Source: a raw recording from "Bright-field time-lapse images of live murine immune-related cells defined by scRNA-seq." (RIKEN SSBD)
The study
Single live mouse cells were filmed, then isolated by an automated cell picker and profiled by single-cell RNA sequencing, which gave each cell its type. One set covers three cell lines (T cell, leukemia, hematopoietic progenitor); the other covers primary peripheral blood mononuclear cells (CD4+ T, CD8+ T and B cells).

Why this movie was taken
It is one of many recordings linking a cell's label-free appearance over time to its sequencing-defined type; it was not chosen for any event. The cell is a primary blood B cell. No treatment, stimulus or control is recorded; medium, temperature and substrate are unknown. Greyscale transmitted light, Nikon Ti2-E inverted microscope, 20x objective, one focal plane; brightness is optical contrast and depends on focus, not a reporter. 30 frames, 1 min apart, 0 to 29 min. The single panel is a 32 x 32 µm crop, enlarged 4x to 0.08 µm per pixel, with fixed contrast and no averaging. The crop appears re-centred on the cell in each frame (inferred), so travel cannot be measured and surrounding objects may shift. Any other cell in view is of unknown type.

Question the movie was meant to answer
What do the outline, size and internal texture of this B cell look like over 29 min, and do they change?

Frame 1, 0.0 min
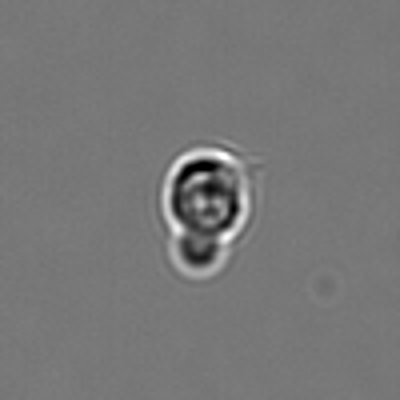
The system is a single primary B lymphocyte from mouse blood, alive and unlabelled. A resting B cell is mostly nucleus: compact chromatin fills it, leaving a thin rim of cytoplasm with a few mitochondria and other organelles. Its membrane is held to an actomyosin cortex by linkers such as ezrin and moesin. Balanced cortical tension keeps a suspended lymphocyte round; local weakening or tearing of that cortex lets internal pressure push out a bleb, while polarised contraction can form a rear uropod. The recording asks whether outline, size and texture hold steady over 29 minutes before the cell's identity is read from its RNA.

The cell starts out asymmetric. Its main body is about 6-7 µm across, as expected for a small resting lymphocyte, and its mottled interior probably combines chromatin clumps with overlying organelles, which bright-field cannot separate. From one pole a smooth, rounded lobe roughly 3 µm long projects through a broad neck and lacks that granularity. This looks most like a bleb of organelle-poor cytoplasm, but a uropod or an adhering platelet or cell fragment is possible. Faint, thin lines at the opposite shoulder could be fine surface projections or diffraction fringes. The sharp, refractile edge suggests an intact membrane, though one frame cannot establish viability.

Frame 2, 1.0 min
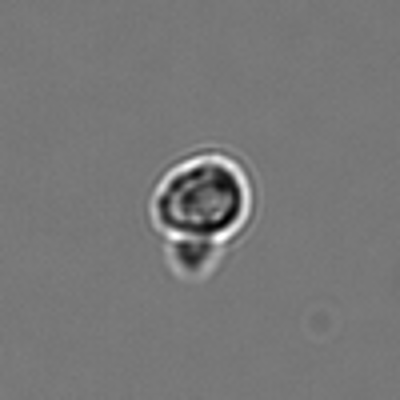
The B cell is actively remodelling its cortex: within one minute its body changes from slightly elongated along the lobe's axis to broader across it, with one flank flattened and the adjacent side pushed out. A body that was merely rolling could also present a new profile, but the lobe changes form too while staying at the same pole. It keeps its roughly 3 µm length, yet its round end becomes a tapered wedge.

That taper weakens my bleb reading, since pressure should keep a bare bleb rounded. It fits better with a lobe whose actin cortex has reassembled and is contracting, or with a uropod-like tail; an attached fragment remains possible. A bright boundary now nearly crosses the neck, which could mean constriction or a slight focus change, so separation is not shown.

The interior now looks like a ring around a paler centre, probably the nucleus and organelles shifting with the body, although focus contributes. The fine lines at the shoulder are gone, so they were transient projections or optical fringes.

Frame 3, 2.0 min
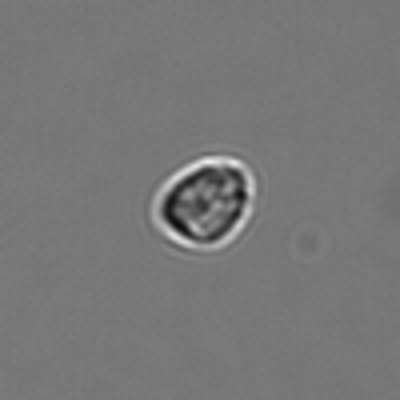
The B cell has lost its tail-like lobe from the outline within a minute because the main body has moved onto the lobe's ground, leaving a single closed, blunt-cornered cell. The small round object nearby and a larger, out-of-focus one at the edge of view keep the same spacing at 1 and 2 min, so they give a fixed reference. Against them the body shifts about 6 µm in the lobe's direction: its rear edge advances about 6 µm, and its leading edge ends about 4 µm beyond the lobe's former tip. Simple retraction should have pulled that tip back toward the body. Flow of the body into the lobe, probably helped by rear contraction, fits better, and the pace is plausible for a crawling lymphocyte; rolling or drifting over the lobe could look the same. No detached fragment is in view.

The ring-like interior has become a patchwork, probably from organelles and nucleus shifting or turning, with focus contributing. The cell's still-angular outline suggests its cortical tension has not yet evened out.

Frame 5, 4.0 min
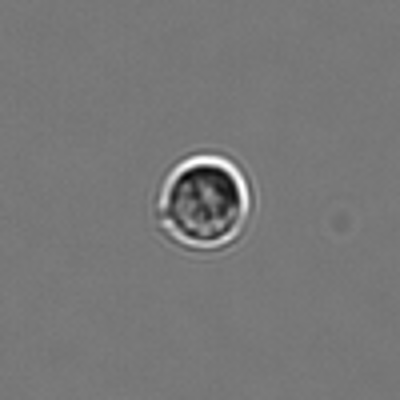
The B cell has rounded up, going from angular to nearly spherical in two minutes, with most of the change in the second. At 3 min it was still a teardrop with a short tip at one pole; by 4 min its outline is almost circular, about 7 µm across including the bright rim. Cortical tension has probably evened out around the cell, pulling it toward the shape with the least surface for its volume. Its slightly smaller outline fits a flattened or elongated body becoming rounder, without requiring volume loss. The stronger bright rim agrees with a thicker cell, though focus could contribute.

Rounding is incomplete: a tiny bump and break in the rim sit nearly opposite the earlier tip. This could be a retraction remnant carried around by rotation, a new small protrusion, or attached debris; one-minute sampling cannot distinguish them. The interior remains mottled, so rounding has not visibly erased its nuclear and organelle texture.

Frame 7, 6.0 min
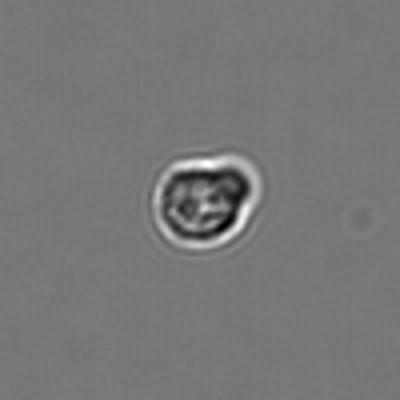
The B cell's rounding proves to be a brief pause: its cortex breaks symmetry again, first on one side and then on the other. By 5 min the flank that carried the small bump has lost its refractile rim, and faint lines extend just beyond it. The cell may have thinned there into a low, sheet-like protrusion, which would make the bump its beginning, though a tilted or defocused edge would look similar.

By 6 min that flank is closed and smooth, while a broad, blunt lobe bulges from the opposite side, near the earlier tip's pole. It lengthens the cell to nearly 9 µm, including the rim, with width almost unchanged. Local cortical weakening plus contraction elsewhere could push it out; rolling could instead have carried the first protrusion around. Its return near the former pole hints at persistent polarity, but rotation makes that uncertain. The lobe has a dark border and internal contrast, so it is less clearly organelle-free than the first. The reorganised interior could reflect shifting contents, rotation or focus.

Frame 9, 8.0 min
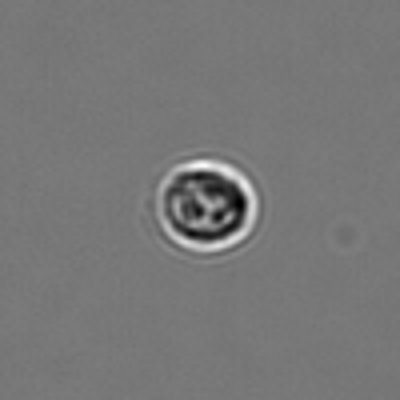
The B cell loses its second lobe within a minute by moving into it, rounds up, and then begins to lose that symmetry again. By 7 min the outline is nearly circular, about 7.8 µm across including the rim, down from almost 9 µm along the lobe axis. Measured against the small round neighbour, whose spacing to a second object was constant earlier, the body shifts about 2 µm in the lobe's direction. The rear edge comes forward by about 2 µm, and the lobe side advances about 1 µm rather than pulling back. Contraction at the rear could drive such flow into a bleb; rebuilt cortex retracting the lobe fits less well. A dark patch inside the cell, probably a chromatin clump or organelle cluster, keeps roughly the same place through 8 min, which argues against a large tumble, though smaller rotation remains possible.

By 8 min the cell is slightly oval, roughly 8 by 7.4 µm, with a blunt corner near the former lobe, and it has hardly moved since 7 min. The opposite rim is weaker, with faint lines beyond it, possibly a thin protrusion or only tilt and diffraction. This repeated, reversible remodelling, with the rim still intact, fits a live, contractile cortex better than progressive collapse.

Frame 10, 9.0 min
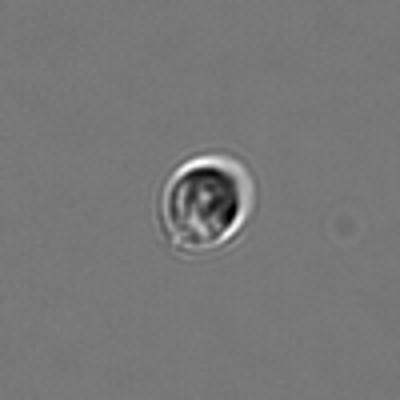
The B cell is polarising again, along an axis with a pale cap at one end and a small nub at the other. Its rim has broadened into a smooth crescent, just over 1 µm thick, beside the former lobe's pole, while the dark, granular body has narrowed from about 6.6 to 5.4 µm across. The cortex may be letting organelle-poor cytoplasm into a shallow bleb or thin protrusion there while the nucleus and organelles sit back. A tilted or defocused cell could also make such a lopsided rim, so a bleb is not established.

Opposite the cap, a tiny bump interrupts the rim, much like the one at 4 min. Its reappearance makes a simple retraction remnant less convincing and hints at a recurring, rear-like attachment or contraction site, although rotation could be bringing one feature back into view. The darkest patch stays near the same edge, arguing against a large tumble, but the rearranged interior allows a smaller turn.

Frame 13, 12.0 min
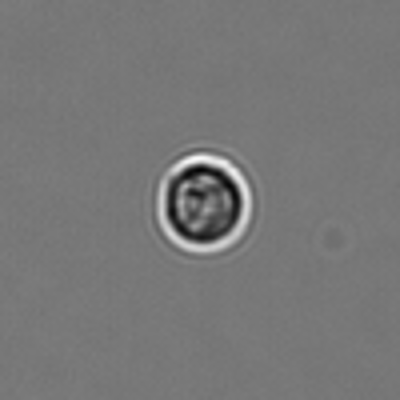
The B cell takes its polarised shape further and then abandons it, rounding up for a third time. At 10 min it tapers to a blunt tip with a gap in the rim, one flank is nearly straight and the pale cap has shrunk. Just a minute later the tip is gone and the outline is almost circular, about 7.7 µm across including the rim. Cortical contraction probably drew the tip in; release of a weak attachment to the substrate could do the same. The continuous rim and dark inner border fit a rounder, thicker cell, though focus contributes.

The tip lies about an eighth of a turn from the 9 min nub, weakening my idea of a fixed rear site unless the cell turned. The dark edge patch can no longer be followed, so rotation remains possible. Near-round phases at 4, 7 and 11 min suggest repeated cycles of contractility or adhesion. At 12 min, slight elongation and faint corners may be early asymmetry, but are too small to call a new protrusion.

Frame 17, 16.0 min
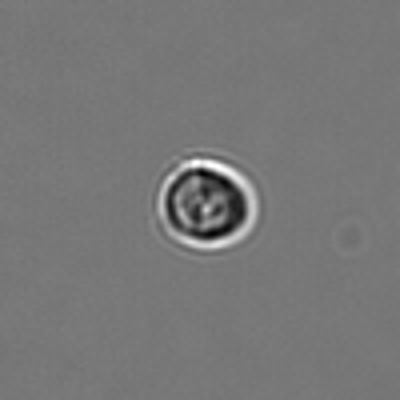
The B cell polarises more strongly than before and starts to travel, after moving less than about 1 µm per minute while near-round. At 13 min its rim breaks at two points on opposite flanks, with a line crossing the interior between them, perhaps a cortical fold or movement during exposure. By 14 min it is a teardrop about 9 µm long, with a pale, smooth cap and a pointed tail where the rim opens. Measured against the fixed small neighbour, the cell has shifted about 2 µm toward the pointed end, so that end is not simply an anchored rear from which cytoplasm is pushed forward; it may be leading.

At 15 min a small nub and a blunt lobe occupy new positions, both shifted the same way by roughly a quarter turn, and the cell has moved a further 4 µm, broadly toward its former tail side. If they are the same tail and cap, the whole cell has probably turned in plane, although new protrusions could mimic it.

By 16 min the cell has come back about 4 µm, moving toward the lobe, while the nub fades to a faint kink and the outline becomes a blunt oval, about 8 by 7.2 µm. A smooth, dark zone still separates the granular interior from the lobe's end, so rounding has not fully erased polarity. Active crawling is likely, but passive drift or a brief detachment is not excluded.

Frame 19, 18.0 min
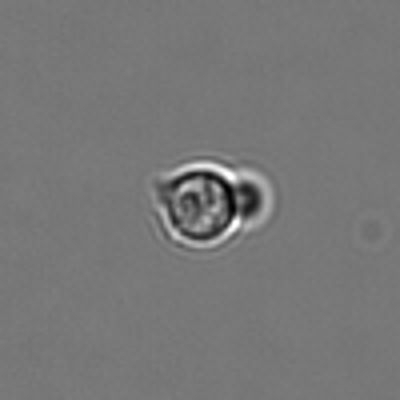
The B cell forms its clearest bleb-like lobe yet, while its granular body rounds, narrows and backs away from it. At 17 min a small, tapered lobe emerges beside the smooth, dark zone left at 16 min. By 18 min it is a rounded dome about 3 µm long, and the cell is more than 9 µm end to end, including the rim. The dark-bordered body has narrowed along this axis from about 6.4 to 5.5 µm, which fits organelle-poor cytoplasm moving into the lobe without added volume. Measured against the fixed neighbour, however, the lobe's outer edge hardly moves, whereas the body shifts almost 2 µm the other way and the far end extends about 1 µm. The cell therefore lengthens partly by drawing away from a lobe that stays in place, perhaps through a local attachment, and not by inflation alone. The dark boundary across the lobe's base could be cortex left behind as membrane detached, or the nuclear edge.

Growth from the cell's own outline makes the attached fragment I considered at the start less likely. The lobe's base has shifted by roughly a tenth of a turn, through rotation or sideways spread.

A pointed nub with an open rim reappears nearly opposite the lobe. It lies on the side toward which the body has moved, so it may be a leading protrusion instead of a uropod-like rear.

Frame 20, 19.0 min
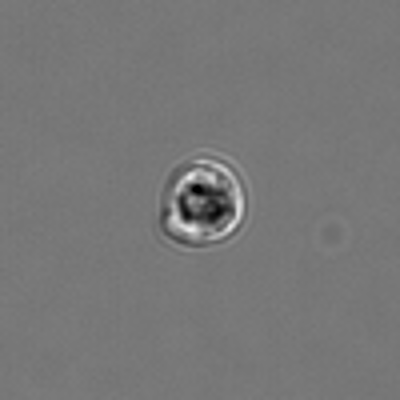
The B cell has lost its dome-shaped lobe from the outline within a minute, shortening from more than 9 µm to a rounded body about 7 µm across, and it did so by moving into the lobe. Measured against the fixed neighbour, the body shifts about 3.5 µm in the lobe's direction and comes to rest centred on the place the lobe occupied. The rear edge advances about 3.4 µm, while the lobe side advances about 1 µm and does not pull back. Rear contraction driving body flow into the bleb would do this; in other amoeboid cells, bleb inflation at the front goes with retraction at the back [PMC9337749]. A contracting cortex drawing the bleb back into a stationary body does not fit.

The thick refractile rim and its dark inner border have given way to a thin rim around coarse, dark internal patches, so the cell has probably tilted, changed height or flattened as it moved. No detached fragment is visible.

A paler margin along the flank that carried the nub resembles the 5 min thin edge. A small notch there, about a tenth of a turn from the nub, may be its remnant. The dark patches do not by themselves show chromatin condensation.

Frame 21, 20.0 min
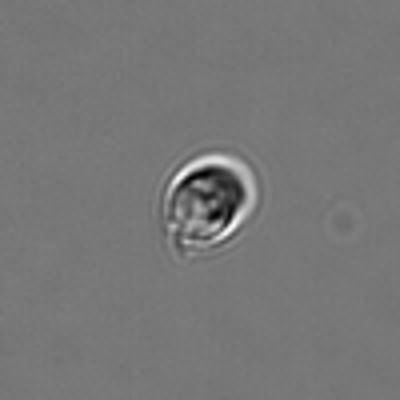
The B cell restores its front-rear polarity within a minute, so the round shape at 19 min was another brief pause. Its body lengthens to about 8 µm along the axis and narrows to about 6.5 µm across. A smooth, pale cap just over 1 µm thick spreads around one end, and the opposite end carries an open rim with faint lines reaching about 1 µm beyond it. Contraction toward the rear is probably pushing organelle-poor cytoplasm forward again, although a tilted cell could also give a lopsided rim.

The tail forms close to the 19 min notch, which supports my reading of that notch as a remnant of the rear. A rear that persists through rounding would let the cell repolarise this quickly. The faint lines could be retraction fibres or a thin tail held by adhesion, with diffraction contributing.

The coarse interior patches give way to finer mottling inside a dark border, so the 19 min texture was a reversible change in tilt, height or focus, not lasting chromatin condensation.

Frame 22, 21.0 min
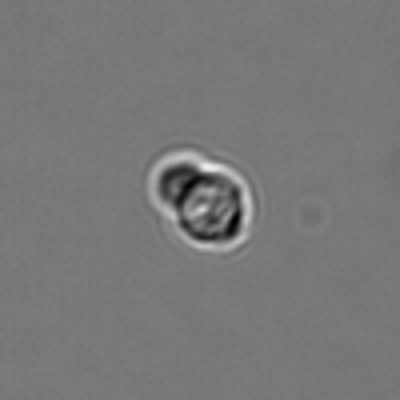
The B cell returns within a minute to the figure-eight form seen at 18 min, this time because its body moves off and leaves a large, bleb-like lobe behind. The lobe is a smooth dome about 3-3.5 µm long, and the cell is more than 9 µm end to end, including the rim. Measured against the fixed neighbour, the lobe's outer edge is no farther out than the cell's edge was at 20 min, while the opposite edge advances about 3.4 µm and the body shifts almost 3 µm away from the lobe. The neighbour is nearer for that reason. The lobe therefore trails at this moment and may be held by the substrate; it was not simply pushed outward by pressure.

The dark-bordered body is smaller and rounder, about 5-5.5 µm across, consistent with contraction partitioning cytoplasm between body and lobe. Coarse granules stay in the body, and a dark arc across the lobe's base could be detached cortex or the nuclear edge holding them back.

The lobe sits about a quarter turn from the 20 min cap. The open tail is gone, but a blunt corner lies nearly opposite the lobe. A turn of the whole polarised cell would explain both; the rearranged interior cannot exclude a new lobe on a former flank.

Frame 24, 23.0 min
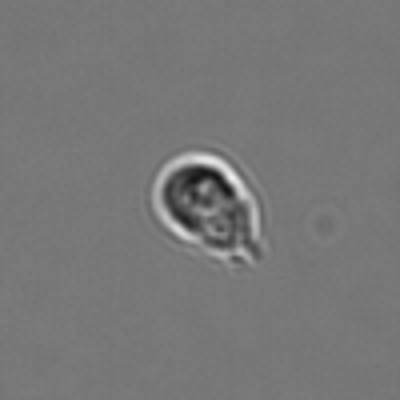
The B cell converts its bleb into a broad front while the opposite end draws out into a tail, giving a hand-mirror shape. At 22 min the lobe keeps its pole and its place on the dish, but the dark arc across its base has faded and one side of its neck has smoothed out. Old cortex at the base may be disassembling, as in blebs of other cells, or the nucleus may be moving out of the way. By 23 min mottled contents fill the rounded former lobe end. Measured against fixed objects nearby, the body moves about 2 µm toward the lobe, whose outer edge advances slightly, so forward flow of the body into the bleb, probably driven by rear contraction, fits better than retraction.

The narrower rear, with a small ring-like organelle or vesicle cluster, ends in two short prongs, stretching the cell to between 10 and 11 µm. They emerge near the 21 min blunt corner, where the rim was already kinked at 22 min. The far end stays where it was on the dish while the body moves away, as expected for a rear or retraction fibres held by adhesion. This is movement over a couple of micrometres; sustained migration is not shown.

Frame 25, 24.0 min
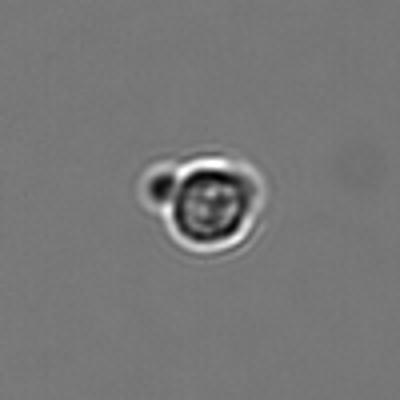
The B cell has reversed, rounded its body and now trails a compact bleb-like lobe from the side of its former front. Measured against the larger, out-of-focus object that has kept a fixed spacing to the small neighbour, the body has jumped more than 5 µm toward the side that carried the prongs. The former front has withdrawn by about 4 µm, and the edge now reaches beyond the former prongs, so the cell has run over its tail rather than pulled it in. The front filled at 23 min did not settle into a lasting migratory shape. A closed, strongly refractile rim replaces the prongs, and the body is about 7.7 µm across; with the lobe the cell spans roughly 10 µm.

The lobe, about 3 µm long, is separated from the body by a bright boundary across a tight neck. It could be a remnant of the old front left trailing, or a new bleb pushed through weakened cortex; an attached platelet or fragment is possible. It is not the small round neighbour, whose fixed position now lies under the body's opposite edge and which is hidden there. The lobe's uniformly dark core may be lensing by a small, rounded lobe rather than dense contents.

A shallow, pale bulge on the far flank, near that hidden object, may be a second weak spot, a leading edge, or tilt.

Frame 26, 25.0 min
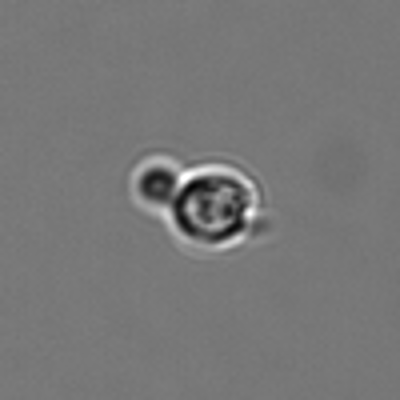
The B cell's bleb enlarges while its body narrows and a short stub appears almost directly opposite. The lobe grows from about 3 to nearly 4 µm long, and the body shrinks across from about 7.7 to 7 µm, including the rim. That pairing fits pressure driving organelle-poor cytoplasm through a neck that is still open. The bright boundary across the neck has largely given way to near-continuous dark borders. Growth at the same pole makes an attached platelet or fragment, or a shrinking tail carried round by rotation, less likely, although a change in height or focus could also enlarge the lobe's profile. Its paler centre is probably lensing rather than new contents. Measured against the fixed out-of-focus object, body and lobe together have moved about 1.5 µm farther away from the lobe's side, so the lobe is still trailing.

At the opposite, leading pole the rim is broken by a bright spot, and a faint stub reaches 1-2 µm beyond it. The stub need not be a rear: it could be a leading protrusion or a tether. The rim break lies close to the expected place of the small round neighbour, now hidden under this edge, so contact with that object, or its image through the cell margin, may contribute. The pale bulge at 24 min has gone. Coarse internal patches lie toward the stub, as expected if organelles stay out of the bleb.

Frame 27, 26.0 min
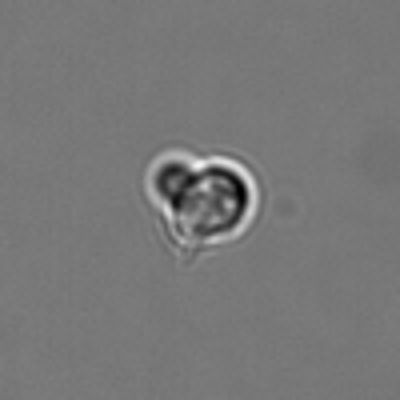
The B cell reverses again and now moves bleb-first, its body running forward into the bleb while a tail-like contact appears at a new place. Measured against fixed objects nearby, the lobe advances about 2 µm in its own direction and the body almost 4 µm, so the two close up: the lobe's centre lies about 1.4 µm nearer the body's and the cell shortens by about 1 µm, while the body stays near 7 µm across. Because the bleb's outer edge moves forward, body flow into it fits and retraction by rebuilt cortex does not, although tilt could add to the overlap. The dark arc between them could be residual cortex or the nuclear edge.

The former stub site has closed under a smooth, strong rim, while a short, frayed tip opens about a quarter turn away, beside a flank with thin parallel lines, perhaps retraction fibres or membrane folds. Because the lobe barely turned, simple in-plane rotation cannot explain this. Protrusions or adhesions probably form at several sites, weakening the single, persistent uropod I favoured.

The faint, small round object beyond the old stub site is the same neighbour seen from the start, uncovered as the cell moves off it, and is not membrane left behind by the stub.

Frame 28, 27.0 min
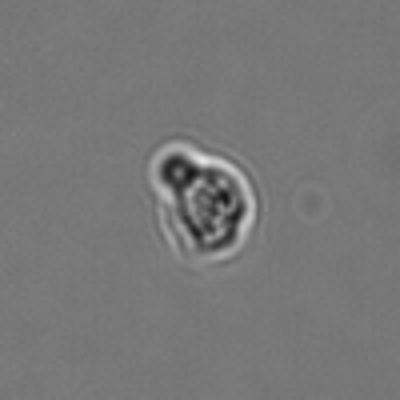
The B cell continues bleb-first but has not completed the merger I described at 26 min: its bleb persists at the same pole while the body lengthens and narrows behind it. Measured against fixed objects nearby, bleb and body each move a further 2 µm or so in the bleb's general direction, while the rear end hardly follows, so the cell is stretched. The lobe stays about the same size, yet its centre is again about 4 µm from the body's, up from roughly 3.4 µm, and the dark-bordered body has narrowed from about 6 to 5 µm. A rear still held by adhesion, or contraction around the body, could stretch the cell this way, although a change in tilt would also separate overlapping parts. The notch at the bleb's shoulder has smoothed, as at 22 min, so body and lobe are probably still continuous.

The frayed tip is gone, and that end is blunt, with a weak rim beside a flank bordered by clearer, parallel lines. The tip may have retracted or spread into a thin membrane sheet or fold there; diffraction could account for some lines.

The small round neighbour is about 2 µm farther away because the cell has moved off; that object itself has not shifted.

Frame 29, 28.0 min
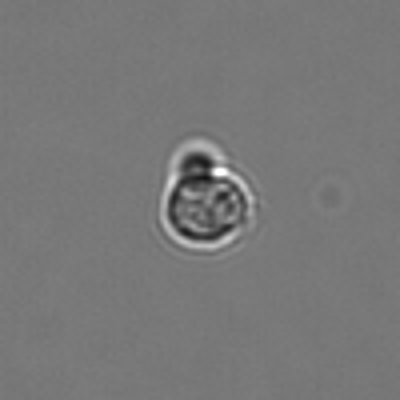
The B cell draws its rear in and rounds its body up beside a bleb that stays in place, so the stretching at 27 min was brief. The dark-bordered body widens across the lobe axis from about 5 to 6 µm, and the whole cell shortens from roughly 10 to 9 µm. Measured against the fixed neighbour, the bleb's centre shifts by only about 0.3 µm while the body swings almost 2 µm past it and the trailing end comes forward by about 1.6 µm. The blunt end and lined flank are replaced by a smooth, convex edge. Loss of a weak adhesion there, or more even cortical tension, would let the body recoil this way.

The bleb looks shallower and nearer the body, which fits the body closing on it, with overlap through tilt possible. One shoulder is sharply notched and the other runs smoothly into the body, while a dark band, perhaps residual cortex or the nuclear edge, crosses the base. The lobe has shifted around the body by about a tenth of a turn because the body moved; the lobe may be resting on or attached to the substrate.

The rim now weakens and frays on a different flank, about a third of a turn from the lobe. If this is a new thin protrusion or contact, it further weakens a single fixed rear; tilt could look similar.

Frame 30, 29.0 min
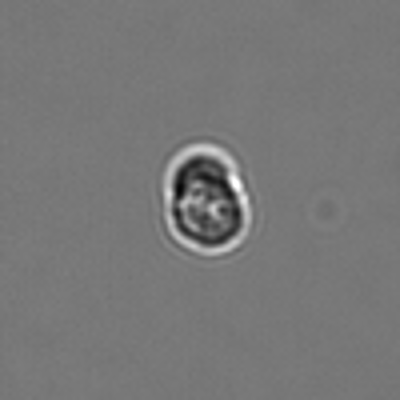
The B cell is absorbing its bleb into a single broad oval: the neck has opened and lobe and body now share one continuous rim and dark border. The lobe's dark contents widen across the axis from about 2.5 to 4 µm while the main body narrows slightly, and total length stays near 9 µm. Measured against the fixed neighbour, front and rear edges both advance by about half a micrometre in the lobe's direction. Body flow into the bleb therefore fits better than simple retraction, which should pull the front back, though tilt could contribute. A dark arc still separates the mottled interior from the smooth front, perhaps residual cortex or the nuclear edge, so filling is incomplete. One bright shoulder notch remains.

The flank that was frayed at 28 min is closed and smooth, so any protrusion or contact there was brief.

Over 29 minutes this cell's outline and internal pattern changed repeatedly, with no sustained swelling or shrinkage in profile. It moved back and forth in steps of up to about 6 µm per minute and ended about 6 µm from its start, most of that gained in the first two minutes. Reversible blebbing, polarising and rounding with an intact rim favour a living, contractile cell, but do not prove viability, and movement this reversible is not sustained migration.

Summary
A resting B cell is mostly nucleus, wrapped in a thin rim of cytoplasm and a contractile actomyosin cortex. In other cells, even cortical tension rounds the cell, whereas local weakening lets pressure push out a bleb, which grows over 10-30 s and is retracted over 1-2 min [PMC4632591], so one frame per minute misses the steps. This B cell moved repeatedly between such states. It began with a smooth 3 µm lobe (0 min), lost it by 2 min and was nearly round at 4 min. A second lobe appeared at 6 min and was gone at 7 min. The cell rounded again at 11 min, formed a tailed teardrop at 14 min and carried a dome-like bleb at 18 min that left the outline by 19 min. Another lobe at 21 min filled with mottled contents by 23 min, opposite a two-pronged tail. A compact lobe at 24 min enlarged by 25 min and partly merged into a broad oval at 29 min.

Two background objects keep the same spacing to within about 0.3 µm throughout, so the cell's movement can be read against them. From 7 to 13 min, mostly near-round, it moved less than 1 µm per minute, less than a free sphere of this size should diffuse, so it was probably held weakly. Otherwise it moved in steps of up to about 6 µm, often reversing, and ended about 6 µm from its start. When the lobes of 1, 6 and 18 min vanished, the body had moved into each; they were not simply pulled back. Contraction probably drove these changes, but rotation, tilt and passive drift may contribute, and myosin was not measured.

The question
The movie answers clearly for outline and partly for size and texture. The outline changes repeatedly: lobed at 0, 6, 18, 21 and 24 min, nearly round at 4, 7 and 11 min, tailed at 14 and 23 min, oval at 29 min. The rounded cell measures about 7-8 µm including its rim, and extended shapes reach 9-11 µm. No sustained swelling or shrinkage appears in profile, but one focal plane cannot give volume. The mottled interior rearranges throughout and turns coarse at 19 min, then finer at 20 min. Tilt or focus could explain this, so chromatin changes are not shown. One cell cannot define B cells: of two others from the same set, one stayed nearly round for 29 min and one put out brief, thin tails.

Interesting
1. The cell remodels vigorously without a recorded stimulus, gaining or losing lobes within a minute. This could mean basal motility, or a response to handling, temperature or substrate. I am confident of the shape changes, not their cause. Faster imaging with F-actin and membrane labels, myosin or ROCK inhibition, and varied temperature and substrate would test it.

2. Blebs act as fronts at some times and trail at others. The body flows into them at 2, 7, 19, 23 and 29 min, and the cell travels bleb-first from 25 to 27 min; but it draws away from a lobe at 18 and 21 min and reverses with a lobe behind it at 24 min. Confidence is fairly high for these directions, provided the reference objects lie on the dish, and low for the mechanism. Lobes that stay in place at 18, 22 and 28 min may be attached. Three-dimensional imaging with nuclear and cortical labels, plus interference reflection imaging of contacts, would test this.

3. Tail-like sites recur opposite lobes (14, 18, 23, 25 min), but several lie on the side toward which the body is moving, and at 26 min one closes as another opens a quarter turn away. The 23 min prongs alone behave like a held rear. This suggests transient polarity or adhesion rather than a fixed uropod, with low to moderate confidence. Phospho-ERM and CD44 imaging, with adhesion blocking, would test it.

